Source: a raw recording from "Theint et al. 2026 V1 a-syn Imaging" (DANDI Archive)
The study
Lewy body dementias involve alpha-synuclein aggregates in cortical neurons and impaired visual perception. Thy1-jRGECO1a mice were injected in primary visual cortex (V1) with alpha-synuclein pre-formed fibrils, which seed aggregates, or a control solution, then imaged awake through a cranial window over the following months.

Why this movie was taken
It is one of many recordings of spontaneous or grating-evoked activity, made to compare the two treatments; it was not chosen for what it shows. Mouse 432, awake and head-fixed before a black screen, 5 months after injection; its treatment is not stated. Two-photon imaging in upper V1, 41 µm deep. jRGECO1a brightens when neurons and their processes fire; it does not report aggregates. Left: fluorescence. Right: dF/F against each pixel's 30th percentile in this clip, black 0% to white +87%; faint flickering grain is photon noise. The clip is an excerpt (raw frames 2275-2874 of 3000, 10 Hz), four averaged per frame, so 0.4 s apart, 0-59.6 s. Pixels 1.1 µm. Frames are rigidly aligned and smoothed; depth motion remains and bleaching is uncorrected. No stimulus is given; orientation may be rotated or mirrored.

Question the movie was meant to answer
What spontaneous activity do V1 neurons show, and does it differ with alpha-synuclein pathology?

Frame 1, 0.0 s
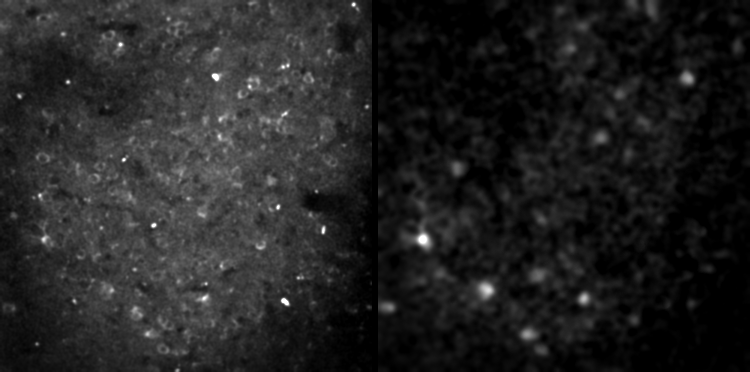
The system is a sheet of excitatory neurons in the upper visual cortex of an awake mouse. The Thy1 promoter drives jRGECO1a mainly in pyramidal cells (PMC6181368). Many somata appear as small rings because the indicator fills the cytoplasm and is largely excluded from the nucleus. The haze between them is neuropil, the unresolved dendrites and axons, and the dark patches are probably blood vessels or their shadows. When a neuron spikes, calcium enters through voltage-gated channels and the indicator brightens within tens of milliseconds. In Thy1-jRGECO1a lines half the signal is lost within about 0.1-0.2 s once a visual response ends (PMC6181368), so each flash summarises recent spikes. With no visual stimulus, firing should reflect recurrent cortical input and the animal's arousal or movement. The study asks whether alpha-synuclein seeding alters that activity; this mouse's treatment is unknown, and aggregates are not visible.

At this moment the network is in a sparsely active state. About half a dozen somata stand clearly above their own baselines, strongest in one cell with a faint process leading from it, while most visible neurons and the neuropil stay near baseline. The most intense compact spots in the fluorescence image mostly show no rise, so they are probably indicator accumulated in lysosomes, as known for jRGECO1a (PMC4846379), or autofluorescent lipofuscin, rather than firing cells.

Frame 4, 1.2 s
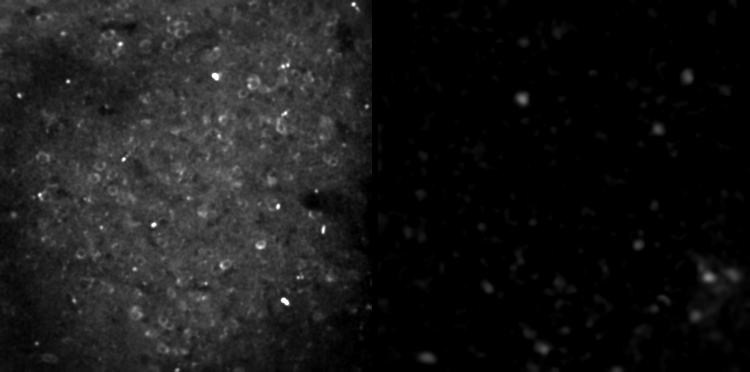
The active set of neurons turns over within about a second as each cell's calcium clears. The first bright cell falls from about 100% above its baseline to 30% by 0.8 s. The strongest transient belongs to a soma far from it, which peaks near 170% at 0.4 s, halves by 0.8 s and is mostly gone by 1.2 s. That separate timing and quick decay fit a short spike burst followed by calcium clearance through pumps and buffers. By 1.2 s a small group of neighbouring somata near the field edge has brightened modestly, perhaps through shared input.

The neuropil signal also drops across the field, from several percent above baseline to about 3% below it. The compact spots, which serve as depth landmarks because they do not follow calcium, keep their contrast, and the cell rings stay matched from frame to frame. A shift in depth is therefore unlikely, and less synaptic and axonal activity is the simpler reading.

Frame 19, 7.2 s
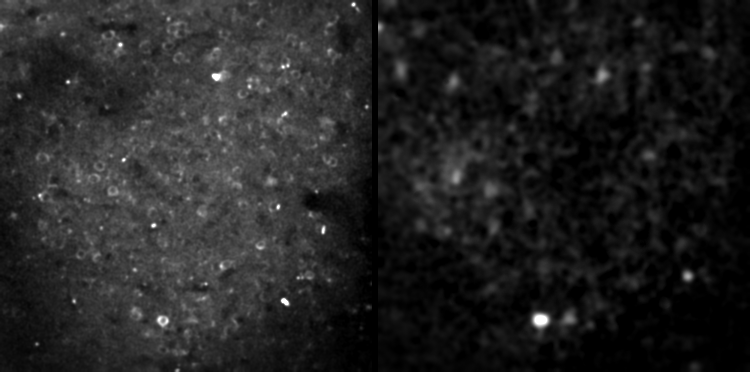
Sparse firing keeps passing between different neurons, against a neuropil signal that rises and falls across the field. The strong cell of 0.4 s fires again at 1.6-2.0 s, reaching about 125% above baseline. Different somata then dominate at 3.2, 4.0 and 6.4 s. The 6.4 s cell belongs to the edge group active at 1.2 s, so that neuron also fires repeatedly.

At 4.8-5.2 s almost every soma falls quiet and the neuropil sinks about 7-12% below its baseline everywhere. The compact, non-calcium spots keep their contrast through this lull, which argues against both a focus shift and a drop in excitation. The likeliest cause is a brief shared withdrawal of synaptic and axonal activity.

By 7.2 s one neuron produces a very strong transient, about 130%, and its cytoplasm lights up around a dark nucleus. Its ring was faintly visible beforehand, so this is a spike burst. A neighbour rises weakly, and neuropil brightens regionally on the far side.

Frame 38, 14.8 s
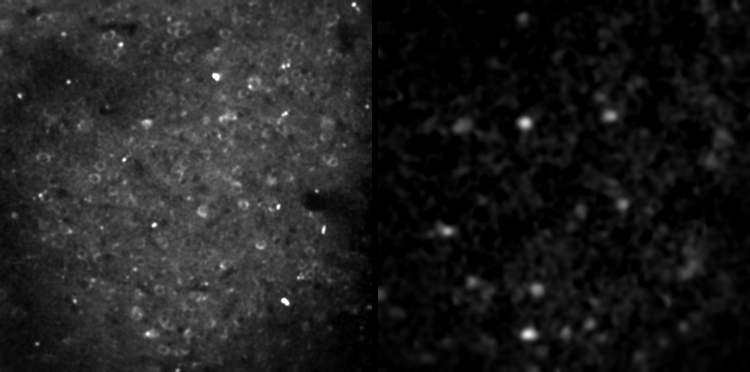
Activity keeps passing between sparse sets of neurons, but small groups now fire together several times. At 7.6 s, while the strong 7.2 s transient is already fading, three neighbouring somata on the far side light up within a patch of raised neuropil, the strongest above 110%. They fade quickly, which suggests one brief shared drive to that patch.

Another soma is rising at 8.4 s, peaks near 9.2 s at about 100% and is back near baseline by 11.2 s. Its ring remains visible, so several bursts probably add up. At 11.2-11.6 s a loose cluster near one edge lights together with a more central cell, then mostly fades by 12.4 s.

At 13.2-13.6 s two somata roughly 70 µm apart fire, and by 14.0 s two more join, all four strongly. By 14.8 s they have dimmed unequally, so their spiking differed in duration. Compact landmarks keep their contrast throughout, so firing explains these changes better than depth movement. Shared or recurrent input is plausible, though chance overlap is possible.

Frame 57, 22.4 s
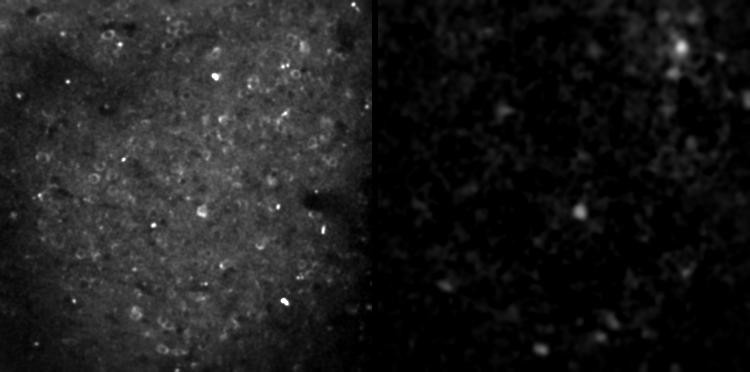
The neurons pass through a quiet spell, then return to sparse, shifting firing. By 15.2 s almost all the cells active at 14.8 s are back near baseline. At 16.0 s the tissue briefly shifts in depth, since the compact landmarks dim by more than a tenth, so that frame's near-silence is not reliable; the landmarks recover by 16.8 s.

From 16.4 s three separate somata lead the recovery, peaking one after another, and activity is again low by 18.0 s. At 18.4 s another neuron fires very strongly and stays bright until 19.6 s, longer than one short burst should last, so it probably keeps spiking. A distant cluster brightens with it, and the neuropil on that half rises to about 14% by 19.2 s while the far side stays near baseline, suggesting regional shared input. All of this has nearly gone by 20.0 s.

The raised neuropil lies on the other side at 20.8 s, with landmarks steady; they dim again at 21.2 s. At 22.0 s a pair of nearby somata and an edge cell fire together, and by 22.4 s one of the pair is still brightest, followed by a central neuron.

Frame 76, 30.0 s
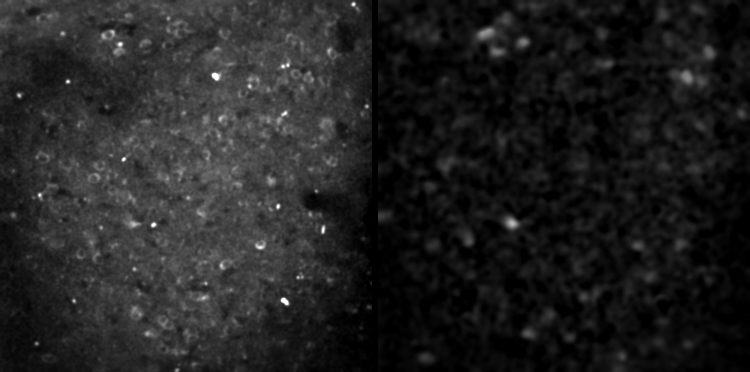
The network enters its second deep lull, then returns to rotating firing in which several neurons reactivate. At 22.8-23.6 s the neuropil falls about 7-11% below baseline everywhere, yet one soma is strongly bright at 23.6 s, so the drop in shared signal does not silence every cell. Compact landmarks keep their contrast, so neither focus nor excitation explains the fall; reduced synaptic and axonal activity is likely.

The neuron that dominated at 18.4-19.6 s fires again from 24.0 s and stays bright to 25.2 s, joined at 24.4 s by a distant cell. Their different onsets give little reason to assume common input. A third soma gives the strongest transient of the interval at 25.2 s, about 125%. Further bursts follow in different cells: one near 27.2 s that also fired at 17.2 s, one at 28.0 s, and one at 29.2 s.

At 30.0 s the 24.0 s neuron fires once more, weakly, with close neighbours, which suggests local shared drive. A central soma with visible processes is also bright; landmarks are steady, so it is probably spiking rather than moving into focus.

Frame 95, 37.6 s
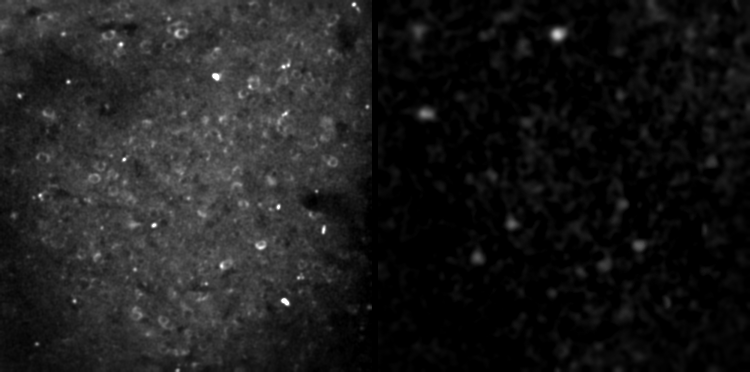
The neurons fire sparsely until a brief group event recruits many of them. At 31.2 s the neuron that burst at 29.2 s fires again, and it is quiet by 32.4 s, when neuropil and most somata are near baseline.

At 34.0 s about ten somata rise together, against about two in a typical frame. The strongest is the central soma seen at 30.0 s, whose cell body and processes fill with signal. Neuropil rises around a cluster of them, to about 13% in that quarter of the field. The event fades over the next second, which suggests a short episode of shared or recurrent drive.

Another soma then fires strongly at 34.8-35.2 s, dims by 35.6-36.0 s and brightens again at 37.2-37.6 s. Its ring stays in view, so it bursts twice. A cell already active in the 34.0 s group reactivates at 36.8 s.

The compact landmarks keep nearly constant contrast at these peaks and lulls, so the central soma's repeated rises and falls are better explained by repeated spiking than by depth movement. Its outline is clear mainly because it brightens when active.

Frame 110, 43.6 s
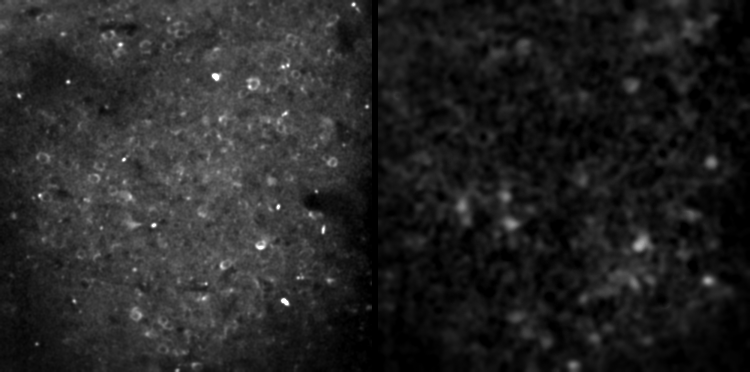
The neurons keep trading sparse bursts, and the interval ends in a broad but modest rise in neuropil. Both cells brightest at 37.6 s are near baseline by 38.4 s. At 38.8 s the central soma that led the 34.0 s group fires strongly again, and at 39.2 s several other somata join as it fades.

A soma beside a dark, probably vascular patch is bright at 39.6 s, dips, then peaks at 40.8 s and is gone by 41.6 s. Compact landmarks are steady at both peaks, so two bursts are likelier than refocusing; its outline is faint at rest. At 42.4 s a neuron with a long-visible ring fires moderately, then fades with its ring still sharp.

Neuropil is low from 42.0 to 43.2 s, yet at 43.2 s one soma bursts strongly, before the shared signal recovers. That cell has fired several times, including weakly at 40.8 s. By 43.6 s neuropil has risen 7-10% in every part of the field while the landmarks hold their contrast. Shared synaptic drive, perhaps linked to arousal, therefore explains the rise better than movement. Most somata still do not fire strongly.

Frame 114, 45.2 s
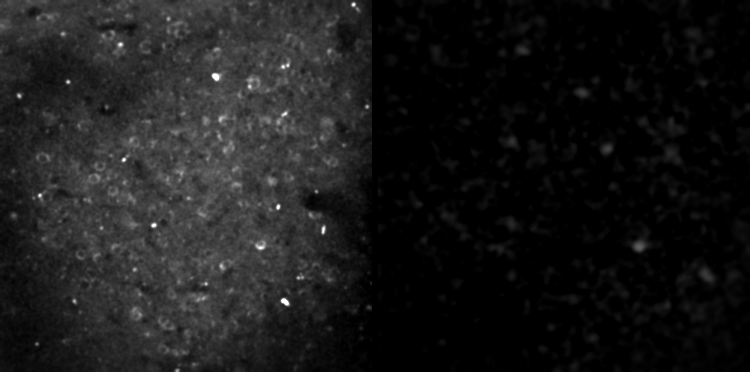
The broad neuropil rise fades over two to three frames and the neurons reach another quiet moment. At 44.0 s several somata on one side are bright, and a repeatedly active soma near the opposite edge peaks sharply, at about 90%, then falls steeply by 44.4 s, as a brief burst would. Neuropil returns close to baseline by 44.4 s, recovers slightly at 44.8 s, and settles at or just below baseline at 45.2 s.

The speed of these changes does not require brain movement: in Thy1-jRGECO1a lines half the signal can decay within 0.1-0.2 s (PMC6181368), and compact landmarks and cell rings stay matched throughout. Waning synaptic and axonal activity is therefore the likelier cause.

A central soma is bright only at 44.8 s, but part of its ring remains faintly visible before and after, and it fired in the same way at 1.6 and 16.8 s. A short burst fits this better than refocusing. The soma that burst at 43.2 s has dropped by 44.0 s and rises weakly at 45.2 s, so it is probably spiking again.

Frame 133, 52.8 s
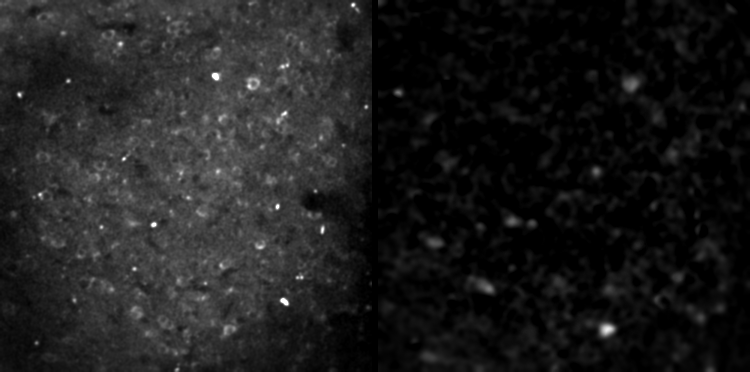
The network leaves its lull abruptly and returns to rotating firing. At 45.6 s several somata fire together, two of them close neighbours, while neuropil rises about 6% and stays raised to 46.4 s, as shared drive would produce. At 47.6 s three separate somata are strongly bright; one had also fired at 45.6 s, so it bursts twice. All three signals are gone by 48.8 s with their rings still visible.

The brightest neuron of 45.6 s fires again at 49.2 s and at 50.8-51.2 s, so the same cell leads three times. Between these, at 50.0-50.4 s, neuropil is raised by 8-9% on one side while the opposite corner stays near baseline. Another soma there bursts at 51.6 s. The central soma seen at 34.0 and 38.8 s stays raised with several peaks from 50.0 to 52.4 s, so it is probably spiking repeatedly.

From 52.4 s the compact landmarks dim or change unevenly, so the tissue has begun to move in depth. At 52.8 s the brightest soma is one that fired strongly at 39.2 s in stable focus; spiking is likely, though refocusing may contribute.

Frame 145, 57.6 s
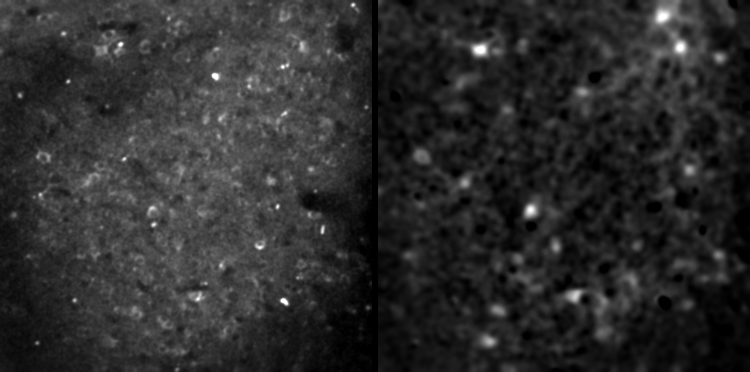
The neurons pass through another brief lull, then many become active in the strongest broad rise so far, while the brain also moves. The compact landmarks dim at 53.6 and 54.4 s, so signals there are uncertain. The landmarks have recovered at 55.2 s, when neuropil is about 2% below baseline and few somata are active.

From 55.6 s one of the pair that fired together at 22.0 s lights up, and at 56.0 s about seven scattered somata join it, which suggests renewed shared drive. A central neuron jumps to over 110% and holds there to 57.2 s. Its ring and the nearby landmark stay in view through 56.8 s, so sustained spiking is likely; it is only partly dimmed at 57.6 s.

At 57.6 s neuropil rises about 12% across the field and about a dozen somata are bright, with both members of the 22.0 s pair among the strongest. The landmarks dim again, so the tissue has shifted. A similar shift at 54.4 s came with only about 3% more neuropil signal, so displacement alone is a poor explanation. Body movement with arousal could produce both.

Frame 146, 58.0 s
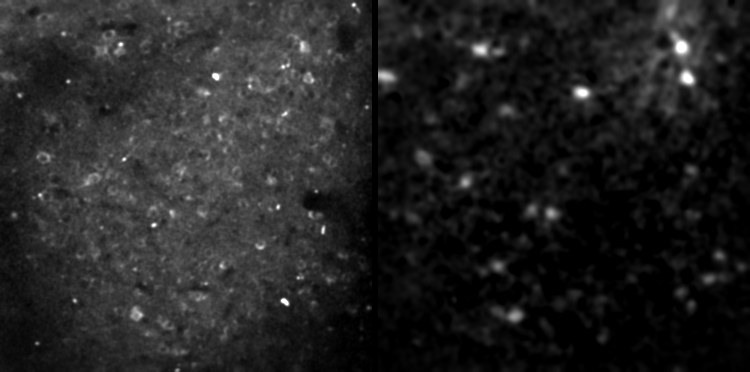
The broad neuropil rise partly collapses within one 0.4 s step, most completely in the half away from the strongly active pair, while the half around the pair stays raised by about 7-9%. The compact landmarks regain part of their contrast and many rings change, so the tissue is moving back in depth, but not completely. Because jRGECO1a in these mice can lose half its signal in under 0.2 s (PMC6181368), falling calcium and movement could both contribute, and this step cannot separate them.

The central soma that held a plateau from 56.0 s now falls steeply, with its ring still faintly visible, so its sustained spiking has probably ended, although the shift may exaggerate the drop.

The neurons around the pair remain the most convincing activity. One of the pair fades, the other becomes brighter, and a third soma close by, which fired strongly at 0.4 and 54.0 s, lights up. Fine streaks in the neuropil there stay raised, so local dendrites and axons are probably active with these cells. Another soma farther off brightens sharply where no ring was visible before the tissue moved, so spiking and refocusing both remain possible.

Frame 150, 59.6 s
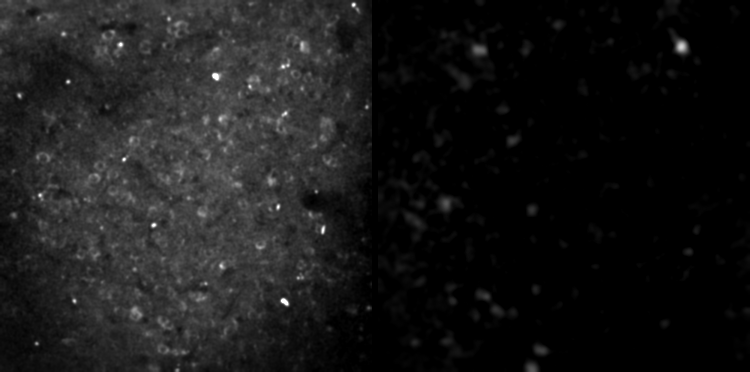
A second broad activation follows, then the network ends the clip in a near-silent lull with one neuron outlasting the rest. At 58.4-58.8 s neuropil is about 9% above baseline across the field and eight or nine somata are strongly bright. The compact landmarks show the largest depth shift of the clip at 58.4 s, so movement and activation again coincide, as they might if the mouse moved.

By 59.2 s neuropil has fallen below baseline and many rings are sharp, because the tissue has returned to its usual depth. A fall in one step is compatible with jRGECO1a decay, so both causes may act. Neuropil sinks further to about 4% below baseline at 59.6 s with the landmarks restored, which supports a real drop in shared drive.

The surviving soma belongs to the strongly active pair and dims only partly by 59.6 s, which favours repeated spiking. The third soma beside them is bright through 58.4 s and nearly gone by 58.8 s, just as the other member of the pair brightens again, so these neighbours are not locked together. The isolated soma I left open at 58.0 s loses most of its signal by 58.4 s; since its outline appears only while the tissue is displaced, I now favour refocusing there.

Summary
Pyramidal neurons in upper V1 take up calcium when they spike, and jRGECO1a turns this into transients that usually fade within about a second, often by half in one 0.4 s frame. Without a stimulus, recurrent input and arousal probably drive the firing. The neurons fired sparsely, typically about two somata strongly at a time, and the active set kept changing (compare 0.4, 18.4, 25.2 and 50.8 s). Many cells fired repeatedly: one dominated at 18.4-19.6 s and again at 24.0-25.2 s, and another led at 45.6, 49.2 and 50.8 s. Small groups fired together at 7.6, 14.0 and 45.6 s, and about ten to twelve somata at 34.0 and 57.6 s. Neuropil rose and fell with its own rhythm, sinking 7-12% at 4.8-5.2 and 22.8-23.6 s, less at 1.2, 42.0, 55.2 and 59.2-59.6 s, and rising broadly at 43.6 s and, most strongly, at 57.6-58.8 s. Compact spots that do not follow calcium held steady through the two deep lulls and the 43.6 s rise, so those swings are probably neural. Depth movement was clear only briefly, at 16.0 and 21.2 s and intermittently from 52.4 to 58.8 s. At the end one soma outlasted the general fall.

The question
Partly. The movie shows sparse, rotating spontaneous firing with repeated bursts in the same cells, brief group events and recurring lulls; convincing examples are 7.2, 18.4, 34.0, 45.6 and 50.8 s. It cannot say whether activity differs with alpha-synuclein pathology: this is one minute from one mouse of unstated treatment, and the indicator does not report aggregates. Neuropil swings of similar size also occur in other spontaneous recordings of this dataset, including two other mice, but their treatments are unstated too, so they are no control. Nothing here should be read as normal, excessive or reduced firing. The last eight seconds are least reliable because of movement. The comparison needs many mice per treatment, motion-checked traces and histology.

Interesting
1. Somatic firing and neuropil signal can separate: one soma is strongly bright at 23.6 s while neuropil is deeply low, another bursts at 43.2 s before neuropil rises, and neuropil rises at 43.6 s with few strong somata. Neuropil may report axons and dendrites of cells outside the plane; in V1 it reflects many processes and fluctuates coherently over at least 200 µm (PMC5519560). Moderate confidence. Test with multi-plane imaging and a calcium-insensitive reference fluorophore.

2. Lulls recur at irregular intervals, and the two deep ones lie 18 s apart. They could follow falls in arousal or shared input. Moderate confidence in a neural origin, since landmarks kept their contrast, but low confidence in the cause. The late rises coincide with depth movement, as if the mouse moved. Test by recording pupil, running and local field potential alongside the reference fluorophore.

3. Compact spots stay bright throughout, mostly without dF/F transients. They may be lysosomal indicator, known for jRGECO1a (PMC4846379), or lipofuscin; whether they relate to age or pathology is unknown. Fairly sure they are not firing somata, unsure of their identity. Test with emission spectra, unlabelled littermates, and histology for LAMP1 and phosphorylated alpha-synuclein at the same sites.

